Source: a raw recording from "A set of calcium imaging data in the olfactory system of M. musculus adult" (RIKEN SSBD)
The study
In vivo two-photon GCaMP imaging of sensory neuron cell bodies, their axon terminals in olfactory bulb glomeruli, and mitral/tufted cells, comparing activity during nasal airflow (natural breathing, artificial sniffing or continuous flow) and during odors at several dilutions.

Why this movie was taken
It is one trial of many, with guaiacol 1:1000 (read from the file label), in a living tracheotomized adult mouse. GCaMP3 (brighter when calcium rises) is in mitral/tufted cells, inferred to be their dendrites in glomeruli. Artificial sniffing is inferred, one cycle per 0.6 s. Odor lasts 12 s; its onset, about 55 s, is inferred, not recorded. Both panels show the same 497 x 24 µm strip, 0.66 µm per pixel. Top: fluorescence, gray. Bottom: dF/F against the mean of 48-53 s: black no change, red +30%, yellow +80%, white +150% or more, blue -25%, cyan -50%. Frames are 0.106 s apart, each the mean of 3 scans, from 48.0 to 75.9 s of an 81 s recording. The dF/F is blurred (4 µm); motion and bleaching are not corrected.

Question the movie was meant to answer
Does calcium in different parts of the strip change during the odor, when and in which direction, and does it follow the sniff cycle?

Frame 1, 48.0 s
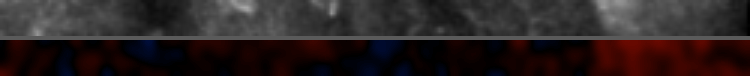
The strip probably crosses several glomeruli of the olfactory bulb, where mitral and tufted cells spread their apical dendritic tufts. Sensory neurons expressing the same odorant receptor converge on a glomerulus and release glutamate onto these tufts, while periglomerular and other local interneurons inhibit them. Depolarization and spikes that invade the dendrites admit calcium, which GCaMP3 reports with some lag; its calcium release has a half-time near 0.13 s at 37 °C [PMC4630588]. In other work, airflow alone can drive some sensory neurons, at least partly by mechanical stimulation [PMC7378796], so a glomerulus can follow sniffing without odor. Guaiacol will test which tufts are excited, which are suppressed, and whether sniff-locked activity survives.

The odor is not yet due, and the tissue is at rest but not uniformly so. The neuropil holds patches of brighter, textured dendrites and a few intense processes, separated by dimmer gaps that may be glomerular borders or vessels. Most of it sits near its own baseline, with weak, scattered deviations close to noise. The bright domain near one end, however, is about 8% above its mean across a broad, continuous area, suggesting shared input to one glomerulus. This could be a sniff-driven peak, a spontaneous burst or slow drift; one frame cannot separate them.

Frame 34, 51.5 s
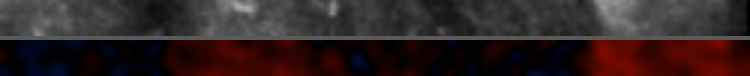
The tufts in the bright end domain are driven once per sniff before any odor, probably by airflow. Calcium across this domain rises and falls with a period of 0.60 s, between about 7-13% above and 9-13% below its mean, in every cycle so far. Such regular swings fit a burst of sensory glutamate with each sniff and clearance before the next, and they make a single spontaneous burst or slow drift unlikely.

The swing keeps a sharp edge where the bright neuropil begins, as expected if one glomerulus shares sensory input. A second domain, around the intense processes, follows the same rhythm at about half the strength (roughly 11% from trough to peak) and within 0.03 s of the same phase, so its airflow drive is weaker but similarly timed. The dim neuropil next to the bright end domain stays within a few percent of baseline and hardly follows the rhythm. The tissue shows no displacement locked to the sniff, so movement is unlikely to produce these calcium swings.

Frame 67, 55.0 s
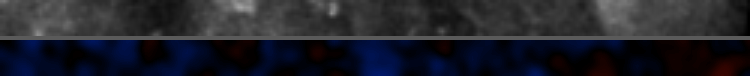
Airflow continues to drive the bright end domain without a break up to the inferred odor onset. Its calcium peaks each 0.6 s at about 7-11% above its mean and falls to about 11-12% below it between peaks, with little change in swing from the first seconds. The sensory drive is therefore neither failing nor building as odor time approaches, and the domain's level at any moment mainly reflects the phase of the sniff.

The domain around the intense processes keeps its weaker rhythm nearly in step. The dimmer neuropil beside them behaves differently: it stays raised for more than a second, from about 52.1 to 53.5 s, reaches about 13% at 53.4 s, then drops back to slightly below its mean. An episode that outlasts two sniffs and is not shared by its neighbours looks like spontaneous activity in another weakly active glomerulus, though a local focus change is possible. At 54.3 s nearly the whole strip is 3-5% low for a moment, close to a sniff trough; this precedes the inferred odor onset, so guaiacol suppression is unlikely.

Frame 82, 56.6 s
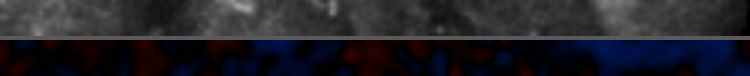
The tufts in the bright end domain go on following airflow, and guaiacol has not yet changed them. Calcium there peaks at 55.1, 55.7 and 56.2 s, about 7-8% above its mean, and falls to about 12% below it at 55.4 and 56.0 s, just as before the inferred onset. Each sniff probably brings a burst of sensory glutamate followed by calcium clearance. A fall of this size within 0.3 s is compatible with GCaMP3, whose calcium release has a half-time near 0.13 s at body temperature in vitro [PMC4630588].

The domain around the intense processes rises and falls with it over a smaller range, roughly 5-8% above to 3-5% below its mean, which supports its weaker airflow drive; the dimmer neuropil follows less consistently. The tissue does not shift in step with the sniffs, so movement is a poor explanation for the rhythm. By about 1.6 s after the inferred onset, no domain shows clear sustained excitation or suppression, so odor either has not reached the epithelium or is still below threshold.

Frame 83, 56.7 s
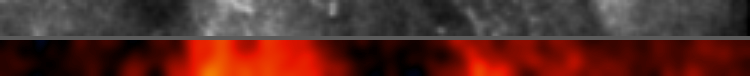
The first probable guaiacol response begins here, in the tufts around the intense processes. Within about 0.1 s this domain goes from baseline to about 35% above its mean, several times its largest sniff-linked rise. A burst of glutamate from guaiacol-sensitive sensory axons could depolarize many tufts at once and admit calcium this fast. A second area, beside a thin process toward the bright end domain, averages about 20%, perhaps as another responding glomerulus. The neuropil between them stays near baseline, so excitation is selective.

The bright end domain, previously the stronger airflow follower, moves only from about 5% below to 10% above its mean, still within its sniff range. Airflow drive therefore does not predict this odor's strongest target. The response starts on the rising phase of the airflow rhythm, as expected if a sniff carries the odor to the epithelium. It lags the inferred onset by about 1.7 s, but in three other trials of this series the same domains switch on at 55.4-55.8 s. The delay therefore probably lies in odor delivery or the inferred time, not in slow neurons. One frame cannot show whether the response will last.

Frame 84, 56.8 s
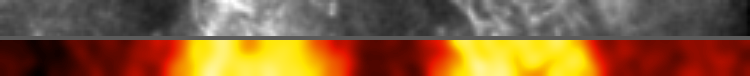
Guaiacol now strongly excites two groups of mitral/tufted tufts, each probably filling its own glomerulus. In about 0.1 s, the domain around the intense processes climbs from about 35% to 92% above its mean. The smaller area noted at 56.7 s proves to be the leading part of a second domain, which jumps from about 20% to 90%. Each spans about 90-100 µm, a plausible glomerular width, and near-simultaneous input from its sensory axons could recruit the whole tuft this quickly. The first domain leads by less than one 0.1 s frame, and it also leads in three other trials of the series, so the small lag probably reflects slightly later or weaker initial drive to the second.

Fine dendrites there now stand out as their GCaMP3 brightens. The thin process at the first domain's border brightens less, by about 40%, and neuropil between the domains rises only about 13%, so a shared brightness or focus change cannot be the main cause. The bright end domain reaches about 18%, already above its pre-odor sniff peaks of 7-13%, so it may be receiving some odor-related drive too. No suppression is evident yet.

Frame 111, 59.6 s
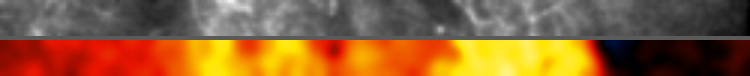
Guaiacol excitation has become sustained in both strongly responding domains, with a deep sniff rhythm on top. The second domain swings between about 85-100% and 130-147%, close to the top of the display range, and the domain around the intense processes between about 65-80% and 125-130%. Both peak together at 57.0, 57.5, 58.0, 58.7 and 59.3 s, so calcium rises with each odor-laden sniff and only partly clears; their low level at 59.6 s is one such trough.

Neuropil between them follows more slowly, reaching about 40% at 57.0 s and 70% at 58.4 s before easing to about 40-50%. Its smaller peaks come roughly 0.25 s after those of its neighbours, so scattered light from them cannot be its main source; a third glomerulus with differently timed input or inhibition is more likely. Far-end neuropil steps to about 15% with the first responses, most on the side facing them, then creeps to 25%.

The bright end domain is transiently excited too. It reaches 30% at 57.0 s, and for several sniffs its troughs, normally about 11% below the mean, stay above it. This elevation fades while the adjacent responder stays high, which argues against scattered light and suggests weak, rapidly adapting drive or growing inhibition.

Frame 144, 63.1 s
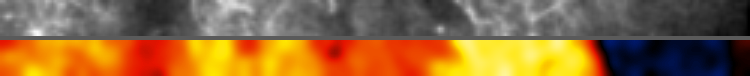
A third population of tufts, at the far end beyond the first responder, is now being recruited by guaiacol several seconds late. Calcium there stays at about 23-29% above its mean until 61.0 s, then climbs to 40% at 61.3 s, 50% by 62.0 s and 58% by 62.6 s, where it nearly levels off. Its dendrites and one bright spot brighten, while the dark gap beside it stays near 30%, favouring a separate glomerulus over scattered light. Less sensitive receptors, slowly accumulating odor or waning inhibition could explain the delay. A chance event or slow focus shift is unlikely, because three other trials show the same step about 5 s after their response onset.

Both strong responders keep their sniff rhythm and adapt slowly: averaged over whole cycles, the second domain eases from about 117% to 110% and the one around the intense processes from about 93% to 86%. The neuropil between them falls from about 46% to 38%.

The bright end domain loses its early odor elevation, its cycle average sinking from about 9% to 4% while it still follows each sniff. Its slightly negative moments at 62.6-63.2 s are sniff troughs, shallower than those before odor, so they give no evidence of inhibition.

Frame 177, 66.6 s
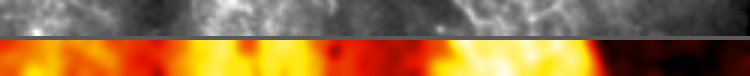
Guaiacol excitation persists in the two strongest glomerular domains about 10 s after their first response, with slow, partial adaptation, and the sniff rhythm survives on top of it. The second domain swings between roughly 75-85% and 120-130% above its mean, and the domain around the intense processes between about 55-60% and 100-110%. Their cycle averages are now about a fifth to a quarter below those of the first seconds, while the depth of the swing, near 50%, has barely changed. Sensory drive therefore still arrives with every sniff, as a gentle adaptation of receptors or synapses would allow.

The bright end domain has returned to about its pre-odor range, peaking 8-13% above its mean and falling 4-9% below it. Its swing is slightly smaller than before odor (about 17% against 21%), which leaves room for mild inhibition but not clear suppression.

The neuropil between the responders falls from roughly 40% to 25-30% by 64.3 s and stays there while its neighbours remain strong, consistent with adaptation or lateral inhibition. The late-recruited far-end tufts climb gently through 50-70%. Their small ripple, about 12%, peaks almost half a cycle away from the strong responders, so sniff-timed inhibition or later input may shape it.

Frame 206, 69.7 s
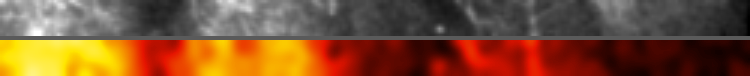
Guaiacol drive is ending, but the glomeruli come off it very differently. The second domain gives its last full sniff peak, about 120%, at 68.3 s, then falls to 35% at 69.1 s and 23% at 69.7 s. Strong responses lasted 11.7 s from 56.7 s, matching a 12 s exposure whose odor arrived and left late by a similar amount; calcium clearance follows. The neuropil between the responders, still 25-38% until 68.7 s, falls to about 10%.

The domain around the intense processes also peaks last at 68.3 s, near 100%, and drops to 28% at 69.1 s, but then rebounds to 62%. The rebound climbs smoothly through a full cycle of the bright end domain, so it is not a sniff-locked response to residual odor; release from inhibition or prolonged network excitation is possible.

The bright end domain begins to follow airflow more strongly, peaking at 17% at 68.8 s and 23% at 69.4 s, against about 8% in the preceding sniffs, while its troughs stay near -10%.

The late far-end tufts climb from about 60-75% to 86%. Their rise began during the odor and steepens at its end, so release from lateral inhibition could contribute but cannot be the only cause; strong lateral inhibition is generally sparse in the bulb [PMC6367436].

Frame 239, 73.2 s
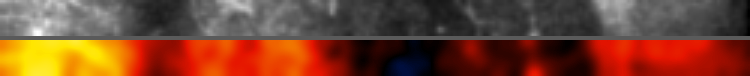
Odor-driven calcium now clears domain by domain, while airflow drives the bright end domain more strongly than before odor. Its calcium swings each 0.6 s from a few percent below its mean to about 28-30% above it, more than twice the height of its pre-odor peaks of 7-13%. Three other trials show the same enlargement, so it is a reproducible aftereffect of odor. Release from inhibition, a sensitized airflow response or a little residual odor could produce it; this movie cannot separate them.

The domain around the intense processes holds a plateau of about 70-80% until 71.7 s, nearly free of sniff rhythm at first. A rhythm then returns as the plateau declines, but reversed: calcium dips when the bright end domain peaks, as at 71.9, 72.5 and 73.1 s, reaching about 40% by then. Each sniff may now bring net inhibition to tufts that remain depolarized; phasic suppression by clean-air inhalation has been seen in other mitral/tufted imaging [PMC6597857].

The late far-end tufts top out near 90% at 70.3 s and ease to about 75%. The second domain sinks to about 10%, its thin processes staying somewhat higher. Neuropil between the responders returns to baseline, dipping slightly below it in places.

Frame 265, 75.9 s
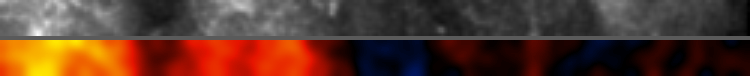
Airflow drive stays strong in the bright end domain, while the last guaiacol-evoked calcium drains slowly from two others. The end domain peaks at 73.7, 74.3, 74.8 and 75.5 s, about 29-31% above its mean, and returns to just below it between sniffs. Its swing is about one and a half times that before odor and shows no sign of fading, so odor has left this glomerulus more responsive to airflow, not depressed.

The domain around the intense processes falls on average from about 45% to 32%, with a ripple of about 16% that peaks at 73.4, 74.1, 74.6 and 75.2 s, roughly half a cycle away from the end domain. The two were nearly in step before and during odor, so the reversal means that the sniff now acts on these tufts differently: inhibition at each sniff, or excitation arriving at another phase, could do this. The far-end tufts ease to about 60-75%, and their small ripple also runs nearly opposite to the end domain.

The second domain is within about 5% of baseline, and the neuropil between the responders averages about 1% below it. That near-complete return leaves little room for bleaching, and shows that the other two domains' persistence is local.

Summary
Mitral and tufted cells receive glutamate from olfactory sensory axons in their glomerular tufts, and GCaMP3 reports the resulting calcium with some lag. The strip appears to cross several glomeruli, inferred from sharp functional borders. Before odor, the tufts of the bright end domain rose and fell about 10% around their mean every 0.60 s, probably driven by airflow; the domain around the intense processes followed at half that strength.

From 56.7 s, about 1.7 s after the inferred onset, guaiacol excited two domains almost together. They peaked at about 130% and 147% on the second odor sniff, swung by about 50% with every sniff, and adapted by a fifth to a quarter. The bright end domain was briefly excited too, to 30%. Neuropil between the responders peaked at 70% at 58.4 s and waned to 25-30%. Far-end tufts stepped up at 61.0-62.6 s and peaked near 90% at 70.3 s.

Both strong responders lost their drive after 68.3 s. The second cleared to 23% by 69.7 s, while the first dipped to 28% and rebounded to a plateau of 70-80% until 71.7 s. At 75.9 s the first and far-end domains were still elevated, while the bright end domain followed airflow more strongly than before odor.

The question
The movie answers it largely. Direction and selectivity are clear: 56.6-56.8 s shows two domains switching on, 57-68 s shows sustained excitation, 61.0-62.6 s shows late far-end recruitment, and 68.3-75.9 s shows different offsets. No domain shows clear, strong suppression.

Sniff following is clear in the bright end domain throughout and in both strong responders during odor, which stay within 0.05 s of its phase. After odor, the first responder's ripple runs about half a cycle away from it; the far-end tufts do so from late in the odor. The tissue shows no displacement locked to the sniff. Absolute latency and sniff phase remain unsettled because odor and sniff times are inferred; three other trials show the same sequence, starting at 55.4-55.8 s.

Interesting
1. The far-end tufts respond about 5 s late, rise further as odor ends, and remain elevated at 75.9 s. Their climb starts during odor, so release from lateral inhibition cannot be the whole cause; slow odor build-up and clearance, or a less sensitive receptor, are alternatives. The time course is clear; the mechanism is a guess. Imaging sensory terminals in the same glomerulus, then blocking GABA receptors locally, would separate input from circuit effects.

2. The first responder dips, rebounds without a sniff rhythm, then ripples in reverse. The second simply clears, so indicator decay alone cannot explain the plateau. Prolonged excitation with sniff-timed inhibition is one guess, late-phase input another. I am confident in the pattern, which recurs in three other trials, and less in its cause. Comparing sensory terminals with mitral/tufted tufts, and stopping the airflow after odor, would test it.

3. The bright end domain gains a brief odor excitation, returns to its airflow rhythm with a slightly smaller swing, then follows airflow about one and a half times as strongly after odor (peaks 28-31% against 7-13%). Mild inhibition during odor and release afterward could explain this, as could sensitization or residual odor. The change is reproducible; the cause is a guess. Varying the odor's duration and comparing odor-free trials would test it.

